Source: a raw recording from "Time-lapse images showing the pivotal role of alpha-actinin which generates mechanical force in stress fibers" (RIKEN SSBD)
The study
The authors reduce the actin crosslinker alpha-actinin in mouse C2C12 myoblasts with an shRNA against all four isoforms and compare them with non-targeting shRNA cells. The collection holds confocal time-lapse of stress fibers, FRAP of GFP-actin on a stress fiber, and 4-hour phase-contrast migration movies.

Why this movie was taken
It is one of several confocal recordings of knockdown cells, to be compared with control recordings. Despite "KO" in the name, this is a knockdown. The live cell is on a fibronectin-coated dish, 3-8 h after seeding, at 37 C and 5% CO2. Green is myosin IIA-GFP; magenta is LifeAct-mCherry (filamentous actin, including stress fibers); overlap looks white. One confocal plane, 21 frames 30 s apart, 0 to 10 min; 0.142 µm per pixel, field 136 µm wide. No stimulus or drug is recorded. Structures outside the plane are not seen. Contrast is fixed separately per channel, so colour balance does not give relative protein amounts. There is no drift or bleaching correction; gradual dimming or colour shift is probably photobleaching.

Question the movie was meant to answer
How are myosin IIA and actin filaments arranged in an alpha-actinin knockdown cell, and do they move or reorganise over 10 min?

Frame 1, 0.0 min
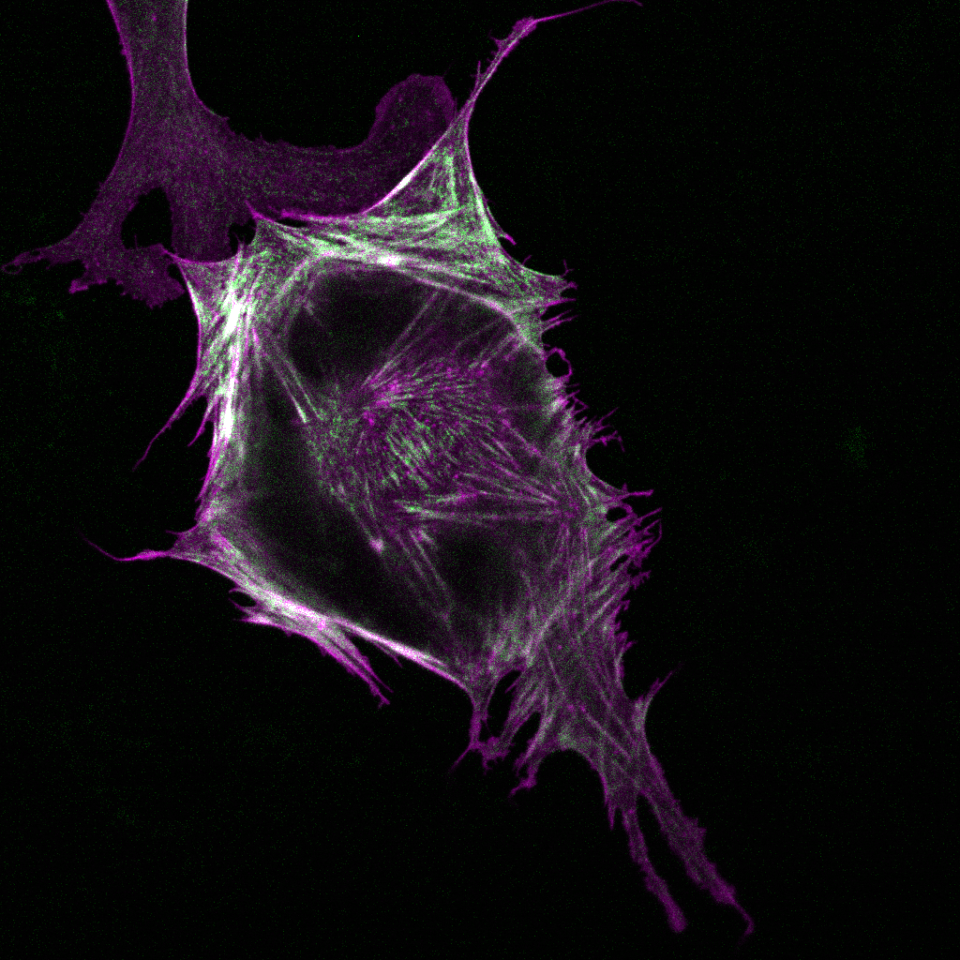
The system is the contractile actin cytoskeleton of a C2C12 myoblast. Myosin IIA assembles into bipolar filaments that pull on actin, and fibronectin adhesions resist that pull, so the actin bundles into tensed stress fibers. In other cells, alpha-actinin crosslinks this actin in bands alternating with myosin and helps hold fibers together under load. The experiment asks how actomyosin is arranged, and how stable it is, when alpha-actinin is reduced.

This cell can still build myosin-bearing bundles. LifeAct and myosin IIA coincide strongly in thick bundles along its margin, and its edges bow inward between pointed corners, as expected of a contractile cortex strung between adhesions. Spiky, actin-rich projections with little myosin fringe the margin; those beside the tapering extension may be retraction fibers, but one frame cannot show retraction. In the centre, short, fine actin filaments and myosin streaks form a dense patch, joined to the periphery by a few straight fibers. At one edge of the patch the filaments already fan out from an actin-rich focus. A non-targeting control cell from the same collection has similar fans, so this pattern does not require the knockdown. The dark zone around the patch is probably cytoplasm whose cortex lies outside this plane, so it need not lack actin. The adjoining cell shows LifeAct but little myosin IIA-GFP and few distinct bundles, perhaps because it expresses less reporter. One cell cannot show what the knockdown changed.

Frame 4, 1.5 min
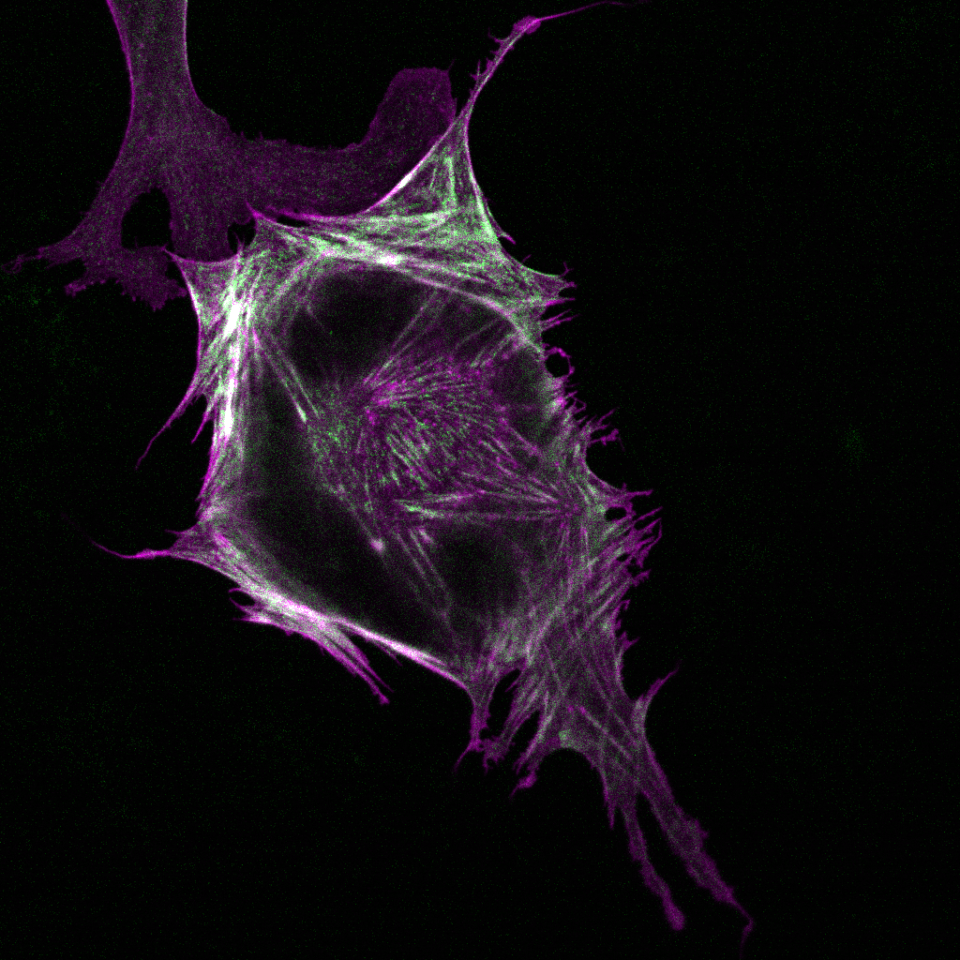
The knockdown cell holds its contractile architecture in a near-steady state. The thick marginal bundles keep their myosin IIA and curvature, and the straight fibers still join the central patch to the periphery, with no break or recoil. The largest shift in the framework is only about 0.2 µm, where the inner bundle that arcs around the dark zone below the upper extension meets the fringed margin; the other bundles I could follow move less. Tension is therefore probably balanced by adhesion, at least over 90 s. Stable position does not mean static molecules, because actin and myosin can exchange within a fiber that stays put. Fine streaks in the central patch vary between frames, but noise and small focus changes prevent calling this remodelling.

The clearest movement belongs to the adjoining cell: its rounded lobe beside the knockdown cell's upper extension advances by 1-2 µm and becomes squarer. The lobe has LifeAct but few bundles, so actin polymerisation against the membrane probably drives it. The marginal spikes and the tips of the forked tapering extension barely move, so there is still no evidence of retraction there.

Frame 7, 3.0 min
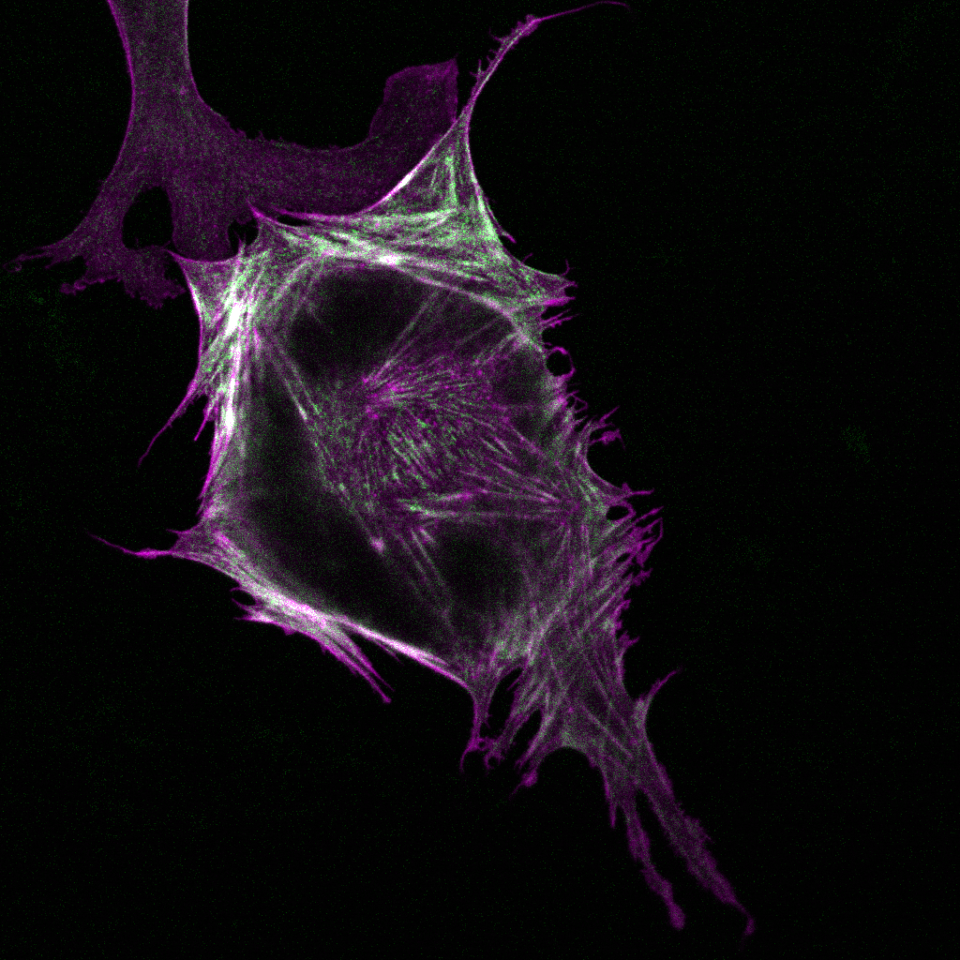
The knockdown cell's framework stays intact for a second 90 s, but part of it has begun to creep inward. The bundles along the outer margins hold still, whereas the inner bundle arcing around the dark zone below the upper extension has moved up to 0.5 µm toward the cell centre since the start, most where it meets the fringed margin. A junction of straight fibers on the tail side of the patch starts to follow, by about 0.2 µm. Nothing breaks or recoils, so myosin pull probably slightly exceeds local resistance there while adhesion balances it elsewhere. How much alpha-actinin remains is unknown, and other crosslinkers or myosin IIA filaments themselves may help hold the actin together.

At the patch edge facing the paired straight fibers, a diffuse actin and myosin mesh gives way to a more distinct, beaded strand. Myosin may be drawing loose filaments into line, but a small focus shift could do the same, so this is tentative.

The adjoining cell keeps protruding: its lobe advances about another 0.7 µm and develops a sharper corner beside the knockdown cell's upper extension. Such persistence supports polymerisation-driven spreading. The swelling near the tip of the upper extension's thicker shaft shrinks; the thread beyond it skirts the edge of the field, so its length says little about retraction.

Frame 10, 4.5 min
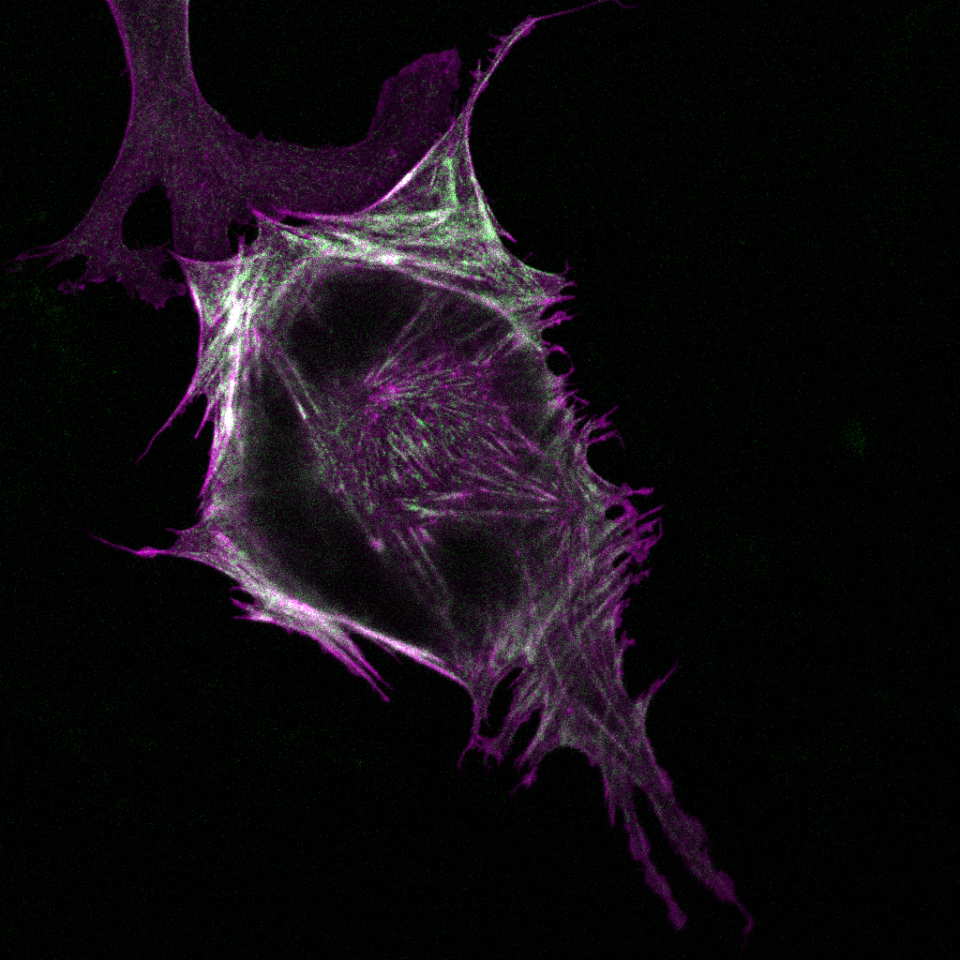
The knockdown cell's contractile framework stays connected while one side of it keeps creeping inward. The inner bundle below the upper extension has now moved about 0.5 µm toward the cell centre, and the straight-fiber junction on the tail side of the patch about 0.4 µm toward the patch, while the bundles along the outer margins stay within about 0.2 µm. Slow movement without breakage fits myosin pull working against adhesions and crosslinks that yield gradually.

At the patch edge facing the paired straight fibers, actin and myosin form a shifting mesh whose strands change shape from frame to frame and whose myosin IIA has become sparser. This weakens my earlier suggestion that loose filaments were being drawn steadily into one strand; local turnover or focus could both explain it.

One branch of the forked tail becomes more beaded, its swellings changing shape behind a thin terminal thread. The tip stays put, so its adhesion probably holds while cytoplasm or cortex redistributes behind it. The upper extension's distal thread is still present, which argues against progressive retraction there.

The adjoining cell's lobe advances unevenly by another 1-1.5 µm, mostly at the corner beside that extension, suggesting locally stronger actin assembly.

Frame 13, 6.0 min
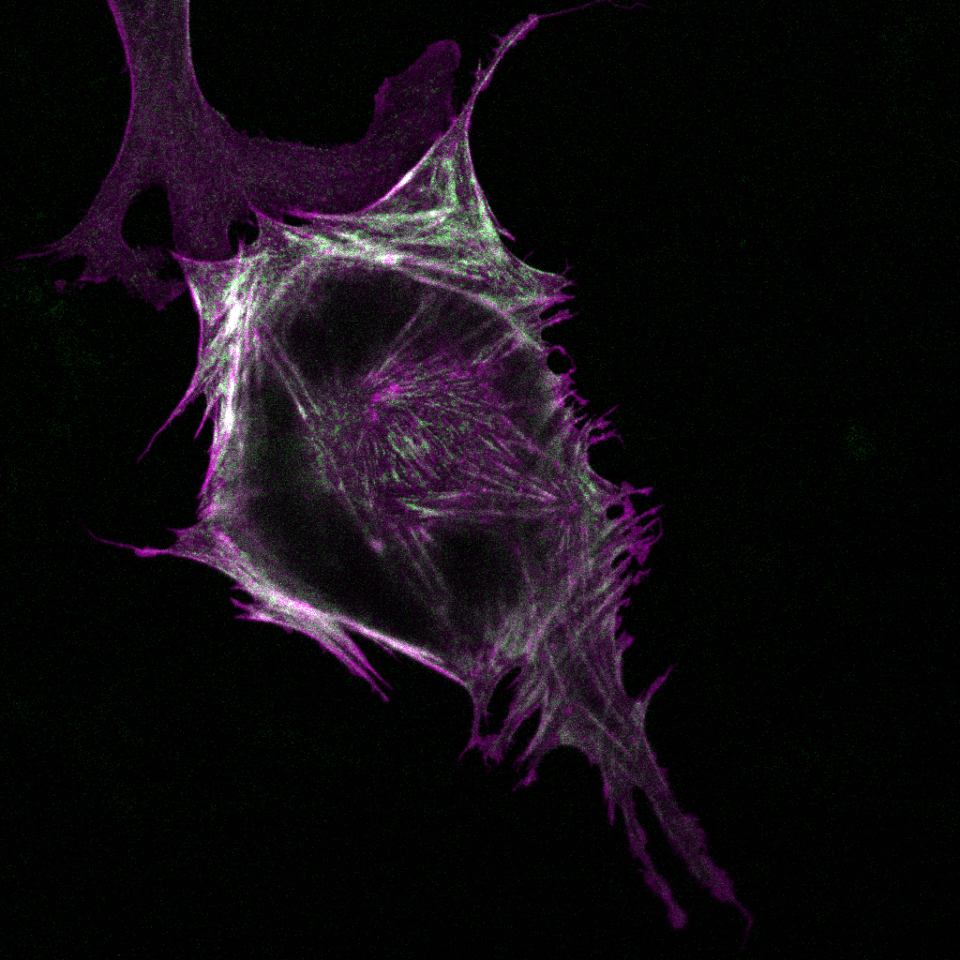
The knockdown cell keeps its fibers connected while actomyosin creeps inward and the central patch reorganises slightly. The inner bundle below the upper extension has now moved about 0.8 µm toward the cell centre, and the straight-fiber junction on the tail side about 0.6 µm toward the patch; the bundles along the outer margins stay nearly still. The steady pace suggests slow contraction, not sudden failure.

The actin focus from which the patch's short filaments fan was there from the start, but becomes modestly more compact and stands out better, and this persists over the last two frames. Myosin may be drawing filaments together there, or actin may be assembling locally; little myosin IIA marks the focus itself, and a slight focus change remains possible. At the base of the upper extension, a straight myosin IIA-rich band broadens slightly toward its distal end but stays continuous.

The adjoining cell's lobe advances about another 1.4 µm at the corner nearest the extension while its other shoulder stalls. The lobe thus narrows into a finger, and a gap opens between its flank and the extension. This strengthens the case for locally concentrated actin assembly.

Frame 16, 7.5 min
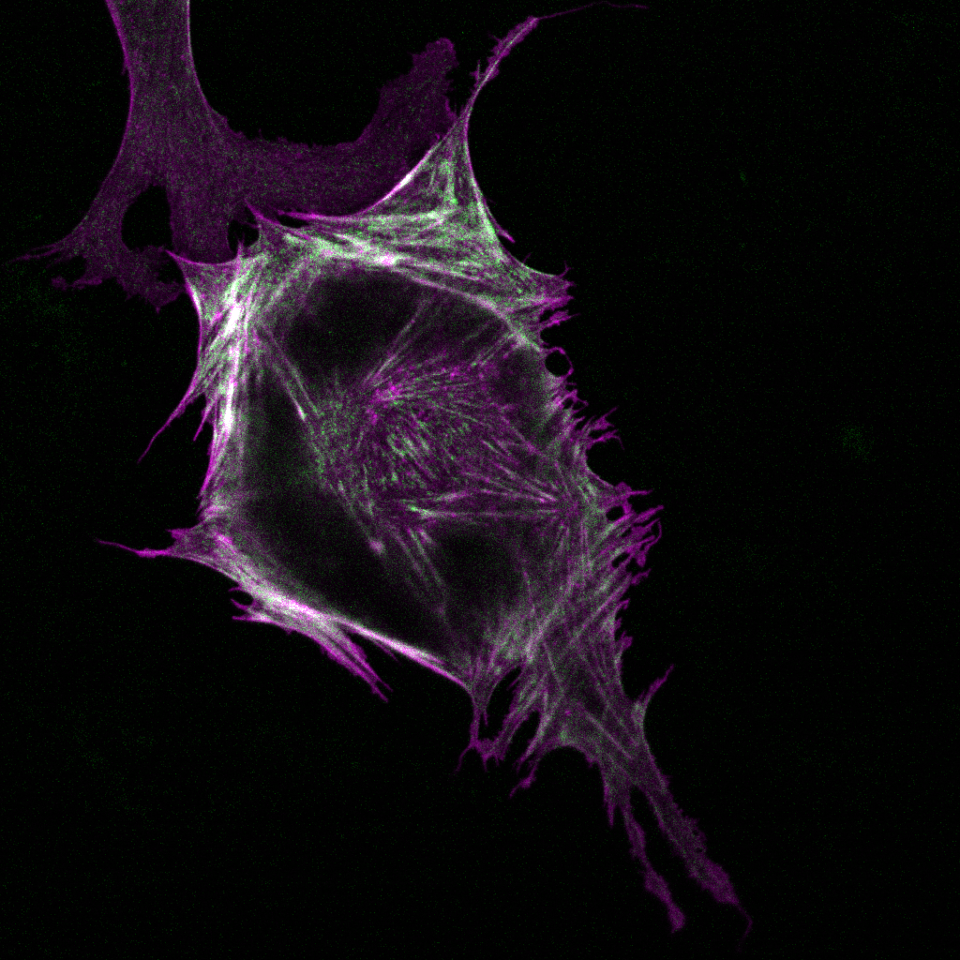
The knockdown cell's inner fibers continue to creep inward under load while its outer margins hold. The inner bundle below the upper extension has moved about 1 µm toward the cell centre and the straight-fiber junction on the tail side about 0.9 µm toward the patch, without breakage. The mesh at the patch edge facing the paired fibers broadens and its myosin IIA returns to roughly its starting level after the earlier dip. Myosin filaments may be assembling on loose cortical actin, but the field's slow drift reverses over these same frames, so more cortex may simply have re-entered the focal plane. The actin focus beside it persists with little change, so I see no sustained contraction toward it.

At the corner away from the tail, the thin process loses about 2-3 µm of visible length while keeping the bulb at its base. This is the clearest sign of retraction so far, although its tip could have left the plane. The marginal bundle behind it does not recoil, so that thread probably carries little of the load.

The adjoining cell's lobe nearly stops: its tip gains less than 0.5 µm, its smooth front becomes ragged and its flanks draw in, so its area begins to fall. Actin assembly there probably no longer outpaces retrograde flow or disassembly.

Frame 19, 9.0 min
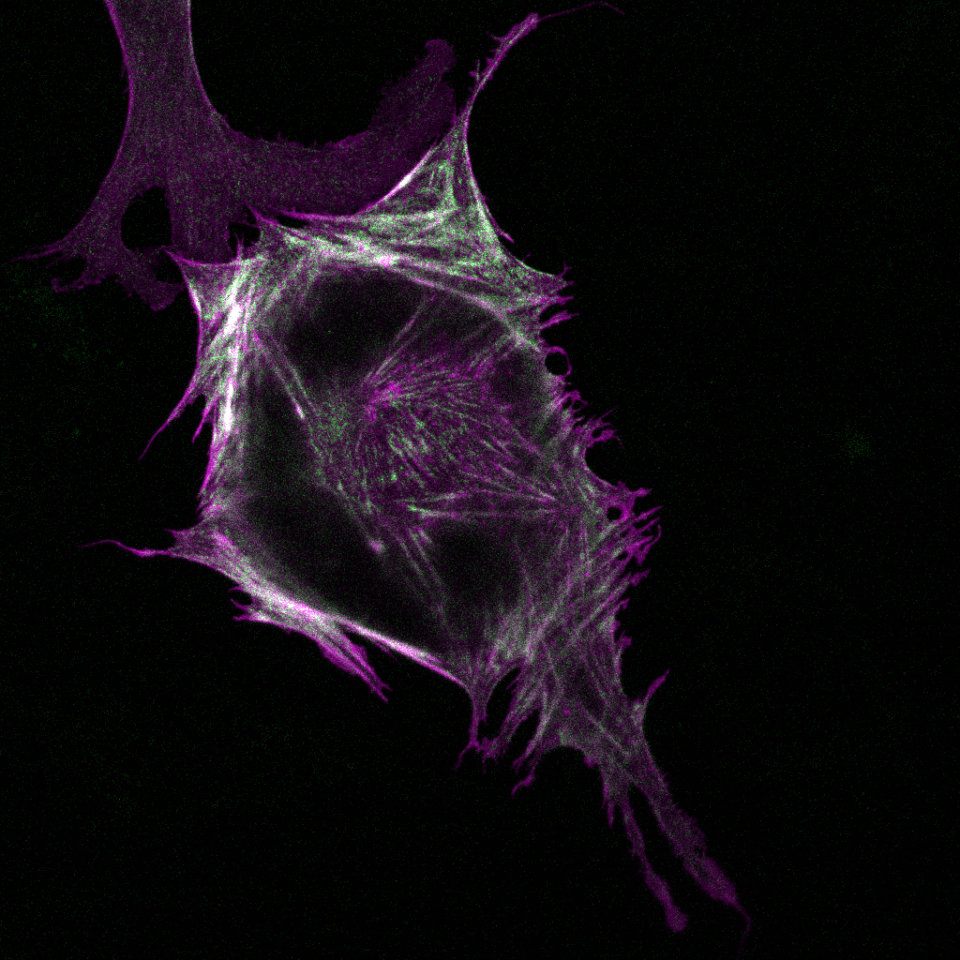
The knockdown cell goes on drawing part of its fiber network inward while its outer margins stay anchored. The inner bundle below the upper extension and the straight-fiber junction on the tail side have each shifted about 1.1 µm toward the centre since the start, at an almost constant pace and without breakage, so the force balance yields slowly there. In the patch, the actin focus persists with short filaments fanning from it, resembling a loose aster. Myosin IIA lies mainly in streaks beside the focus, so local actin assembly fits at least as well as myosin-driven gathering. The neighbouring myosin-dotted mesh stops broadening.

At the corner away from the tail, the thin process is visible again over about 2 µm more length and now bends the opposite way, its tip having swung sideways. My earlier retraction reading no longer holds as a lasting withdrawal: the thread may have re-extended or swung back into the plane, and such swinging suggests a free end that bears little tension. The upper extension's terminal thread looks shorter while its thicker shaft stays fixed.

The adjoining cell's lobe no longer advances and keeps losing area, its narrowing flanks drawn into fine spikes. Its edge is thus withdrawing slowly, probably leaving still-attached points behind.

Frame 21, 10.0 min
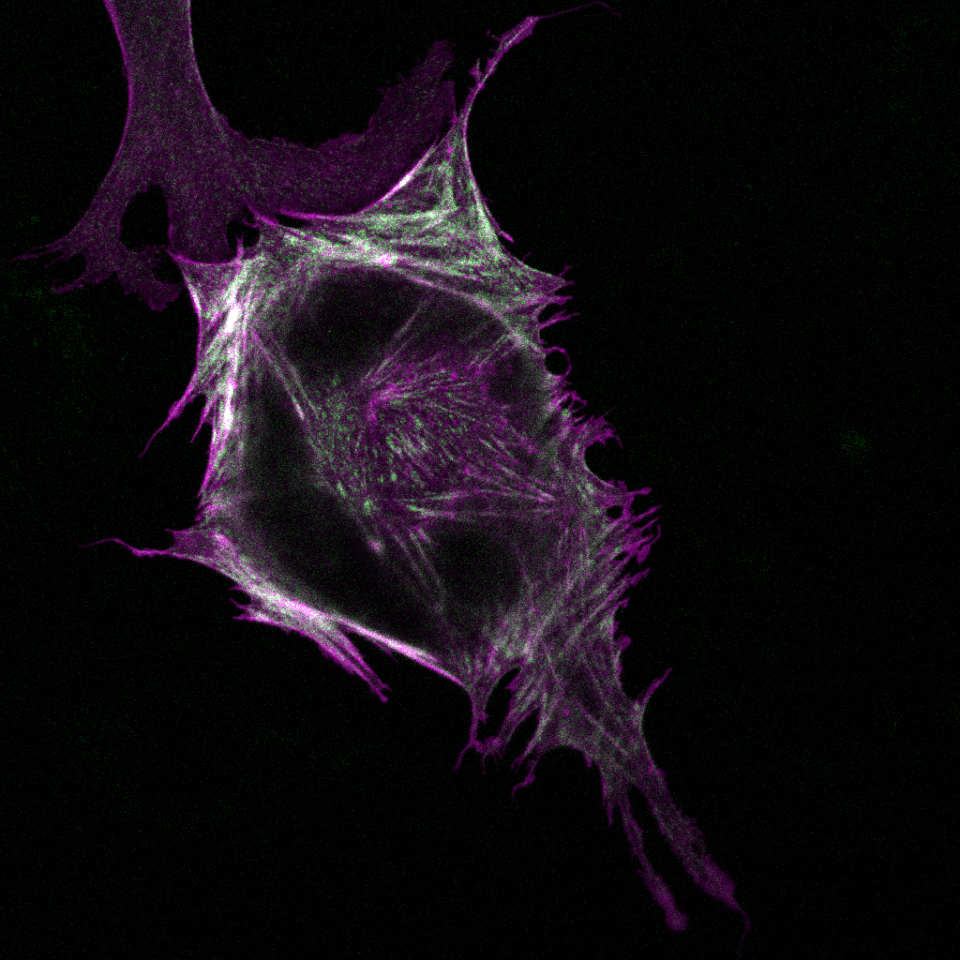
The knockdown cell ends the recording with its contractile framework intact but slowly drawn in. Over the 10 min, the inner bundle below the upper extension moved about 1.1 µm toward the cell centre and the straight-fiber junction on the tail side about 1.1 µm toward the patch. Actin and myosin IIA marks along two thick marginal bundles, the one beneath the upper extension and the one beside the paired fibers, also crept from the two ends toward the middle at roughly 0.1 µm/min, although the outer edges barely moved. Such convergence is what myosin-driven shortening would give while adhesions hold the ends.

At the patch edge facing the paired fibers, myosin IIA looks more clustered in the last frame only, so this may be noise or focus. The actin focus persists without contracting inward.

The corner thread stays extended. The adjoining cell's lobe pushes out a sharper shoulder beside the upper extension by about 1 µm, perhaps a brief local resumption of actin assembly, while its area as a whole still falls slightly.

In other work, depleting all alpha-actinin isoforms sped myosin-driven flow along stress fibers (PMC11347286). Slow flow is visible here, but this cell alone cannot show that it is faster than normal.

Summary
This C2C12 cell carries load through actin bundles pulled by myosin IIA and probably resisted by fibronectin adhesions. From 0 to 10 min its thick outer margins held within about 0.2 µm where I followed them, without breakage or recoil. The framework was not static: the inner bundle below the upper extension and a straight-fiber junction on the tail side each crept about 1.1 µm inward at a nearly steady pace. Actin and myosin IIA along two thick marginal bundles converged from both ends at roughly 0.1 µm/min. Slow myosin-driven shortening between held ends is the simplest reading.

In the central patch an actin focus with fanning filaments was present from the start and became modestly more compact by 6 min. A neighbouring mesh lost some myosin IIA by 5 min and regained it by 7.5 min, together with a reversal of field drift, so focus may explain it. A thin corner process swung and changed visible length without lasting withdrawal.

The adjoining cell, with few bundles and little myosin IIA-GFP, advanced its lobe about 4.5 µm by 6 min, probably through actin polymerisation. It then stalled, turned ragged and lost 7-8% of its area by 10 min, despite a small new shoulder.

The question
The movie answers this partly. All frames show myosin IIA concentrated with actin in the thick marginal bundles, less prominent in the forked tail, and arranged as streaks or clusters among short filaments centrally. Comparing 0 and 10 min shows no gross reorganisation, but slow inward movement of some bundles. Depleting all alpha-actinin isoforms is reported to speed actin and myosin flow along stress fibers (PMC11347286). Over the same 10 min, structures in two control cells moved at least as far overall (median 0.3-0.5 µm against 0.2 µm here), so this cell gives no sign of unusually fast movement; that crude measure mixes sliding with whole-cell movement. Knockdown strength is not shown, and slow dimming prevents reading protein loss from intensity. More cells, with flow measured along matched fibers, are needed.

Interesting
1. The central actin focus resembles an aster and is relatively poor in myosin IIA. A control cell shows similar fans, so it need not come from the knockdown. In HeLa cells cortical asters depend mainly on Arp2/3, not myosin (PMC5316839), but myosin beside this focus could still gather filaments. Its persistence is fairly certain, its cause is not. Fast z-stacks, Arp2/3 or formin inhibition, and blebbistatin (a light-stable form) could separate these.

2. The adjoining lobe grew alongside the knockdown cell's upper extension, narrowed, then slowly shrank. Contact might guide or inhibit it, or it may simply have reached the end of a protrusion cycle. The advance and stall are clear; any contact effect is a guess. Compare isolated and touching lobes, and track membrane contact and Rac activity.

3. The inner bundle and the straight-fiber junction crept inward while the outer margins stayed put. The movement is clear; whether weaker crosslinking, yielding adhesion or ordinary contraction allows it is not. Flow tracking with photobleached marks in control and knockdown fibers, with an adhesion marker and traction-force imaging, would test this.

